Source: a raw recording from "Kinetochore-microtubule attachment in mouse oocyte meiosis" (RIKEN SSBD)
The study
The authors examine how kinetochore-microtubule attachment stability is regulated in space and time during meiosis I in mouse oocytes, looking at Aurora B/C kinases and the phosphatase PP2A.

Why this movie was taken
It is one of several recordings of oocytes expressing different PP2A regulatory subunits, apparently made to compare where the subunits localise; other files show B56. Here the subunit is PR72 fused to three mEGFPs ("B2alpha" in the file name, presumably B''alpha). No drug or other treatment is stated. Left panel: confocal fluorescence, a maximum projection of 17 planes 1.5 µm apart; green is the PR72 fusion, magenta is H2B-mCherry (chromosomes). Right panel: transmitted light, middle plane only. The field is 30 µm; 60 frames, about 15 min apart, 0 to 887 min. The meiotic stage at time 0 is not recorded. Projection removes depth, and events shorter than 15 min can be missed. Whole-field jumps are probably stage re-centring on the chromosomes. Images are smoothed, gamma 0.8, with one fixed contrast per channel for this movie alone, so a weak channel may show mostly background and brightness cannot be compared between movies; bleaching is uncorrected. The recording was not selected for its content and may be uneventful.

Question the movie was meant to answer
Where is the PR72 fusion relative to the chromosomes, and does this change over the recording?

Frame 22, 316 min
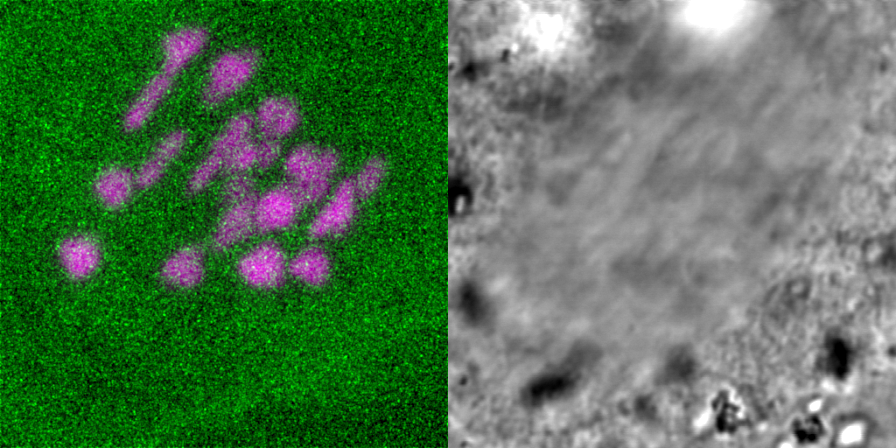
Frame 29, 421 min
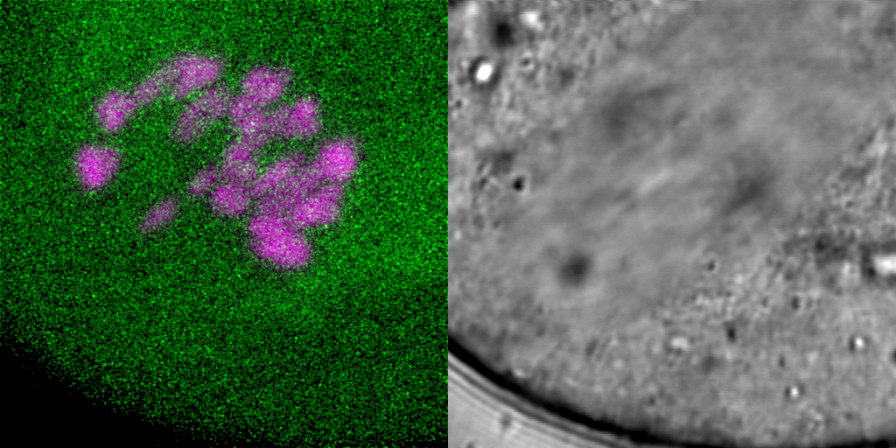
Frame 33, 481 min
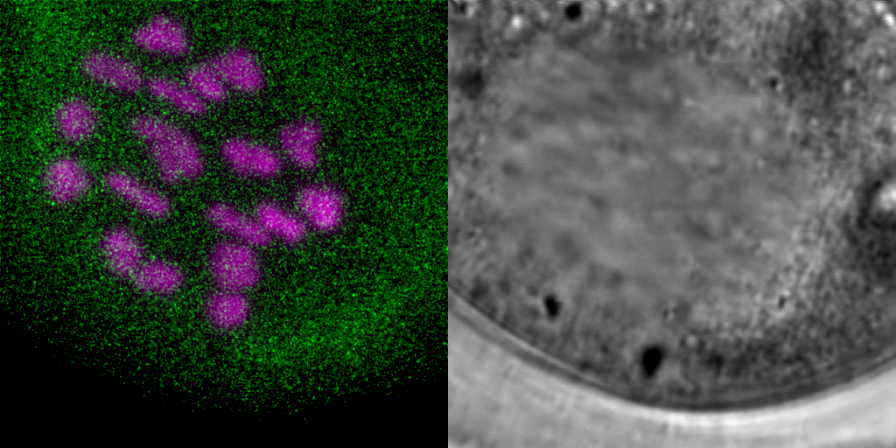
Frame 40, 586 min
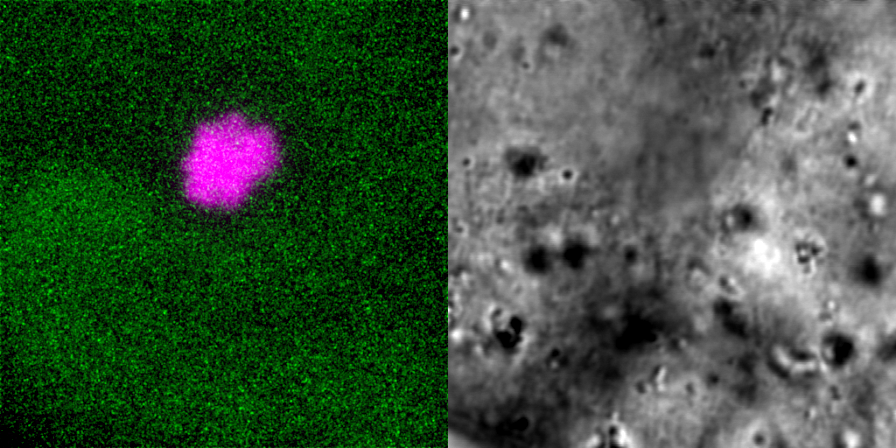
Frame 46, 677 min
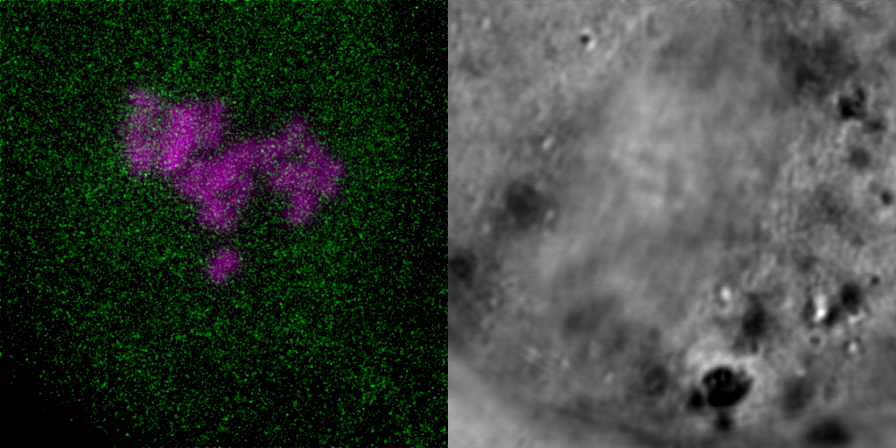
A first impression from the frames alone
Bivalents form a band, lose it, then the oocyte apparently divides while they are still scattered. Seen: the bivalents gather into an oblique band by about 451 min, lie apart by 481-496 min, and still spread over about 20 µm at 526 min. By 541-556 min the cell has bulged and only about half of the H2B signal stays in view. Established: mouse oocytes can enter anaphase I with some misaligned bivalents, but a whole dispersed set one frame before division is extreme. Inference: excess PR72 could compete with B56 for the PP2A core, which would destabilise attachments or alter checkpoint timing. Alternatively, 526 min may already be early anaphase, because the bodies fall loosely into two groups along the axis, or a plate may have formed and split within 15 min.

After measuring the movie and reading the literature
Scattered chromosomes are probably a tilted plate
In one mouse egg the chromosomes seem to line up, scatter and then divide, but flattening a swinging, tilted spindle into a two-dimensional picture could produce most of this, and without the original depth images true scattering cannot be excluded.

The test that would settle this, chromosome positions in depth, cannot be run: the movie is a maximum projection. In meiosis I the paired chromosomes form a disc across the spindle. From the side it is a band; from an end it is a scatter. Projection could therefore produce the reported sequence by itself.

Seen, in one oocyte: the set is narrowest at 451 min (2.9 by 5.1 µm SD), then about as broad as long at 481-526 min (5.0-5.6 by 4.7-5.3 µm). At 541 min about half the H2B signal is in view, inside a bulge.

Evidence for a turning spindle: bivalents and fibre texture swing together. Between 481 and 511 min the bivalents turn by 53 degrees in the image while the best position match is a turn of 6 (NCC 0.72); at 53 degrees the match is no better than chance angles (0.56 against a median of 0.59). A spindle lying flat would carry its chromosomes round. The margin is thin, however: a distant angle reaches 0.66, and 466-496 min has no usable match. Bivalents rearranged as well.

Two of two non-dividing PR72 oocytes (L11, L14) show the same broad state and then a band within 30-90 min, with a clearer mismatch between axis and position. They might also have been finishing alignment, and one longer L14 comparison gave a 36-degree position turn. Two of two B56 oocytes go from unseparated to halved in one frame, so an unseen anaphase is ordinary.

Measurements against this reading: ratios of 1.14 and 1.07 exceed 1. Simulation shows that a flat disc tilted 60 degrees or more reaches about 1, but real scatter of 3 µm does so at any tilt, so this measure is neutral. Both dividing PR72 oocytes (2 of 2, L12 and L3) are broad just before division, and neither B56 oocyte is (0 of 2). Spindle orientation could explain that, but such small numbers cannot exclude an effect of the construct. Whether 526 min is early anaphase is undecided; body counts do not help.

I put tilt as the main cause at about 65% and real misalignment from any cause at about 25%. The proposed competition of PR72 with B56 is untested: no untagged control and no attachment or checkpoint readout. The nearest paper opened, PMC3898714, already describes division with a few misaligned bivalents; nothing new is shown here. Of the source, only the record and abstract were readable.

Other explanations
1. Real incomplete alignment as the main cause of the spread. For: ratio above 1, poorer matching between frames than in sisters, bodies at the neck at 541 min, simulated 3 µm scatter gives similar ratios, 2 of 2 PR72 against 0 of 2 B56 broad before division. Against: similar states in L11 and L14 give way to a band. About 25% as main cause from any reason; some contribution alongside tilt is likely.
2. Early anaphase at 526 min. For: two loose groups, division by 541, and L3 shows a clear oblique split at 511 min. Against: body count does not rise (18 to 20), though the count is insensitive. Undecided, about 50% for frame 36; it does not explain 481-511 min and is compatible with the other explanations.
3. PR72 competes with B56 and dissolves the plate (the cause proposed by the first reader, and a special case of rival 1). No untagged or mEGFP-only control, no attachment, checkpoint or dose readout. Untested; about 5-8%.
4. Drift, focus, bleaching or segmentation artefact creates the spread. Bodies are separate by eye; shape measures are centred. About 2%.

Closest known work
Nearest opened: PMC3898714 (passages). It states that meiosis I is unaffected by rare misaligned bivalents and that the checkpoint response to a few is weak. Same: division despite imperfect alignment. Differs: a few chromosomes, not a whole set, and no PR72. Nothing is left as shown to be new.
PMC12457643 (opened, passages): defines plate and spindle axis by 3D principal components of chromosome positions, the measurement missing here; Kif11, not PR72.
PMC6168559 (opened, passages): protrusion began during anaphase I and never before, 20 of 20 oocytes; fits the bulge at 541 min.
PMC8448345 (not opened, abstract): spindle rotation in meiosis II, a different stage.
PMC3220673 (not opened, abstract): a single bivalent can inhibit cyclin B1 degradation.
PMC10590119 (not opened, abstract): PR72 in heart muscle; no PR72 oocyte study was found.

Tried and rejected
Counting bodies to date anaphase: insensitive. Tilt from bivalent length or coherence: not calibrated; simulated coherence often exceeds the real value even for bands. SD ratio as a test of flatness: the simulation shows it cannot separate tilt from 3 µm scatter. Summed intensity: used only for the halving. A PR72 effect on division time (about 511-541 min in L3 and L12, none by 887 min in L11 and L14, about 345-405 min in the two B56 oocytes): not claimed, since dates and constructs differ and there is no untagged control.

